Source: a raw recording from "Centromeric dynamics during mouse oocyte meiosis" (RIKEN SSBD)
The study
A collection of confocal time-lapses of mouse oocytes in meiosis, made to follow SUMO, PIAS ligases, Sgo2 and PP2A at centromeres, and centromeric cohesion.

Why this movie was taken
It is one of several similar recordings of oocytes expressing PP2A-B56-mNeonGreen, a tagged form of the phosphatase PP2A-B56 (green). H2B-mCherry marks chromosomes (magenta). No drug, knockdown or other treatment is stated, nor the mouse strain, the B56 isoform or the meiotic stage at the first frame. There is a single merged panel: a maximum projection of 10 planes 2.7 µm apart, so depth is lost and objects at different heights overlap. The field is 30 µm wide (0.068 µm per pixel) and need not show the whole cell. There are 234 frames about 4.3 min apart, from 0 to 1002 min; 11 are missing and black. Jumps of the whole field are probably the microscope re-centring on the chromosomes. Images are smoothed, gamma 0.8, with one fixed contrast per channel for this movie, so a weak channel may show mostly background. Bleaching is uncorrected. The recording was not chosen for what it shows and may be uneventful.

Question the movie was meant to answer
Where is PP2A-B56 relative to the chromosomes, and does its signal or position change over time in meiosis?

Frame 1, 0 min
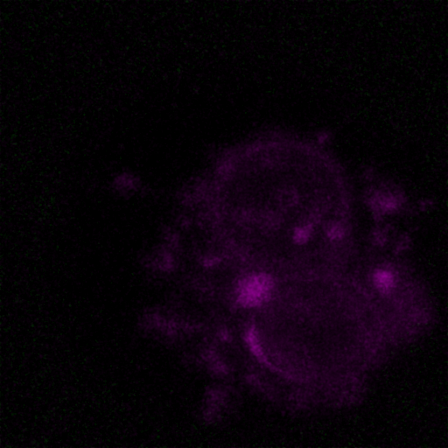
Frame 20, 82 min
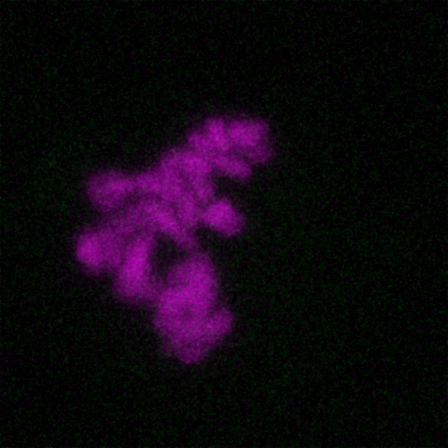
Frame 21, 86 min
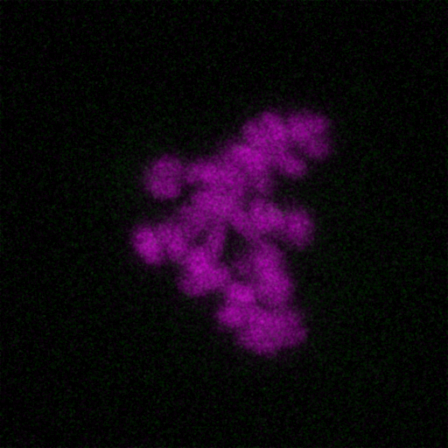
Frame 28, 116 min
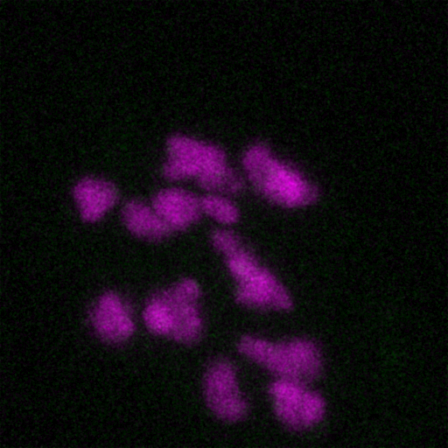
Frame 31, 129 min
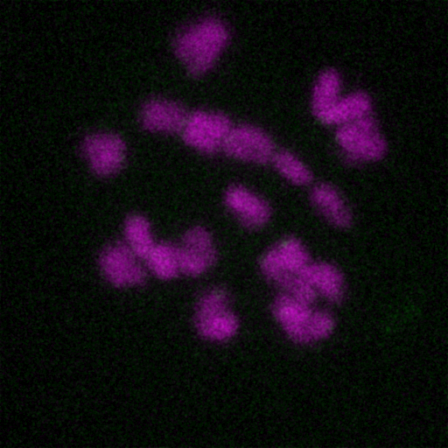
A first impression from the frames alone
PP2A-B56 abruptly fills the nucleus just before or during envelope breakdown. Seen (notes): PP2A-B56-mNG is excluded until 30 min. In the 34 min frame it fills a sharp-edged space about 24 µm wide, more than tenfold above cytoplasm, and it has mostly dispersed by 47 min. Inference: leakage alone would only even out the two sides, so import, lost export or transient retention is needed. A phosphatase that opposes Cdk1 concentrating with the chromatin at the moment of mitotic-type entry is unexpected, and the background does not mention it. The notes record the same burst in three other oocytes of this series. Organelle-free nucleoplasm or a jump in focus could exaggerate the contrast.

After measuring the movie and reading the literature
PP2A-B56 briefly floods the nucleus at breakdown
In four of four mouse oocytes, a tagged phosphatase that is low in the nucleus abruptly fills it one frame (about 4 min) before the chromatin shrinks, brighter than outside by an estimated three- to fourfold rather than more than tenfold, then roughly halves within about 13 min; a leaky nuclear envelope is the likeliest but untested cause.

The cause was not tested: these files have no inert fluorophore, envelope marker or inhibitor, and frames are 4.3 min apart. What is seen is this.

As a mouse oocyte enters division its large nucleus, the germinal vesicle, breaks down. In 4 of 4 oocytes of this series PP2A-B56-mNeonGreen is low in the nucleus and then fills it abruptly, at 26, 30, 34 and 43 min. This is the largest one-frame green rise in the first 99 frames of each movie. Chromatin is equally clear before and after, green is near zero one frame earlier although H2B is bright, and nothing is saturated, so focus, bleed-through or a bad frame do not explain it. In 4 of 4 the main chromatin contraction, a 22-35% loss of H2B area, comes one frame later.

Two parts of the first reader's account need narrowing. The tenfold excess is made by the display: black level clips most of the cytoplasm. A clipping-corrected fit, checked on signal that I clipped myself, gives 3.1-4.8-fold with the old nucleus as zero. Dim nuclear signal before the burst would lower this, and maximum projection and scattering can inflate it; it remains an extrapolation. And the signal does not vanish by 47 min: the displayed excess roughly halves by three frames, and a smaller haze around chromatin keeps 26-36% of it for about 26 min.

The likeliest cause (about 65%) is that the envelope becomes leaky while it still has its shape, as in starfish oocytes. Leakage need not just even out the image, as the first reader assumed: nucleoplasm has no organelles, so equal concentration in free water looks brighter there. In C. elegans oocytes an inert GFP tetramer concentrates in the nuclear volume at breakdown.

Four measurements go against leakage alone. My ratio exceeds the 1.2-2-fold in print. The haze lingers. The peak holds or rises for a second frame in 3 of 4. Green follows H2B after correction for depth from the edge in 3 of 4, though not in the main movie. Retention or import is therefore open, at about 20% for the stronger novel reading. L10 fills over two frames and L13 may start early, which fits either slow leak or import.

The source paper could not be read; the record does not mention the event, and ten searches found no such report for PP2A-B56. The nearest paper opened is the C. elegans one. I call this a new case of a known kind, limited to this fusion in four oocytes. The deciding test is inert mNeonGreen of matched size and charge, in single planes every 10-20 s.

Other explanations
1. Import or loss of export just before breakdown: about 15% as main cause. For: threefold or more; chromatin still spread in 4 of 4 at first fill; L10 takes two frames and L13 rises slightly one frame early (-9.4 to -3.6). Against: the fill is complete in one step in most, and the region shrinks and dilutes from the next frame. 4.3 min sampling cannot decide.
2. Leak followed by retention on chromatin or other nuclear partners: about 18% as main cause; it may add to the best explanation. For: green-H2B partial correlation in 3 of 4, bright foci near chromatin, haze persisting for 26 min. Against: main shows no correlation, and most of the first fill covers chromatin-free nucleoplasm.
3. Display and optics: certain for the 'tenfold' figure; probably part of the remaining excess (scattering, maximum projection). Cannot make a one-frame dark-to-bright change at four different times.
4. Focus jump, bleed-through or a bad frame: under 2%.

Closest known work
Nearest opened: PMC11222656, C. elegans oocytes. Same: a 128 kDa inert GFP tetramer and free tubulin, excluded before, concentrate in the nuclear volume at germinal vesicle breakdown; organelle exclusion proposed as sufficient. Differs: worm; about 1.2-fold for free tubulin; persists to metaphase I. It also reports that a HALO monomer evens out and that charge matters, so enrichment is not universal.
PMC7028370 (opened), starfish oocytes. Same: size-dependent leak with envelope shape kept, then rupture. Differs: dextrans.
PMC7787666 (opened with find terms, no match) and PMC7072534 (same): PP2A-B56 in worm and mouse oocyte meiosis; no passage on nuclear envelope breakdown found with those terms. PMC8013787 (opened with find terms): cohesin protection.
Left as new: the fill seen for PP2A-B56 in mouse oocytes, its timing one frame before the main chromatin contraction, and the slow-fading haze.

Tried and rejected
Displayed ratios: rejected, 4-40 depending on black level. Free-variance clipping fit: biased in the control, kept only as a low bound. Outside-cell zero: fully outside corners are 95-100% clipped, no usable baseline. Cytoplasmic depletion: dimmer at the burst in L10 and L13, marginal in main (begins a frame earlier), none in L4; not supported. Entry wave from one side: gradients 25, 18, 9, 37% of the mean across 24 µm; L13 is uneven, no direction of travel can be shown. My first statements that the signal is mostly gone in 9-13 min and shows no chromatin preference were too strong; a check went against both.

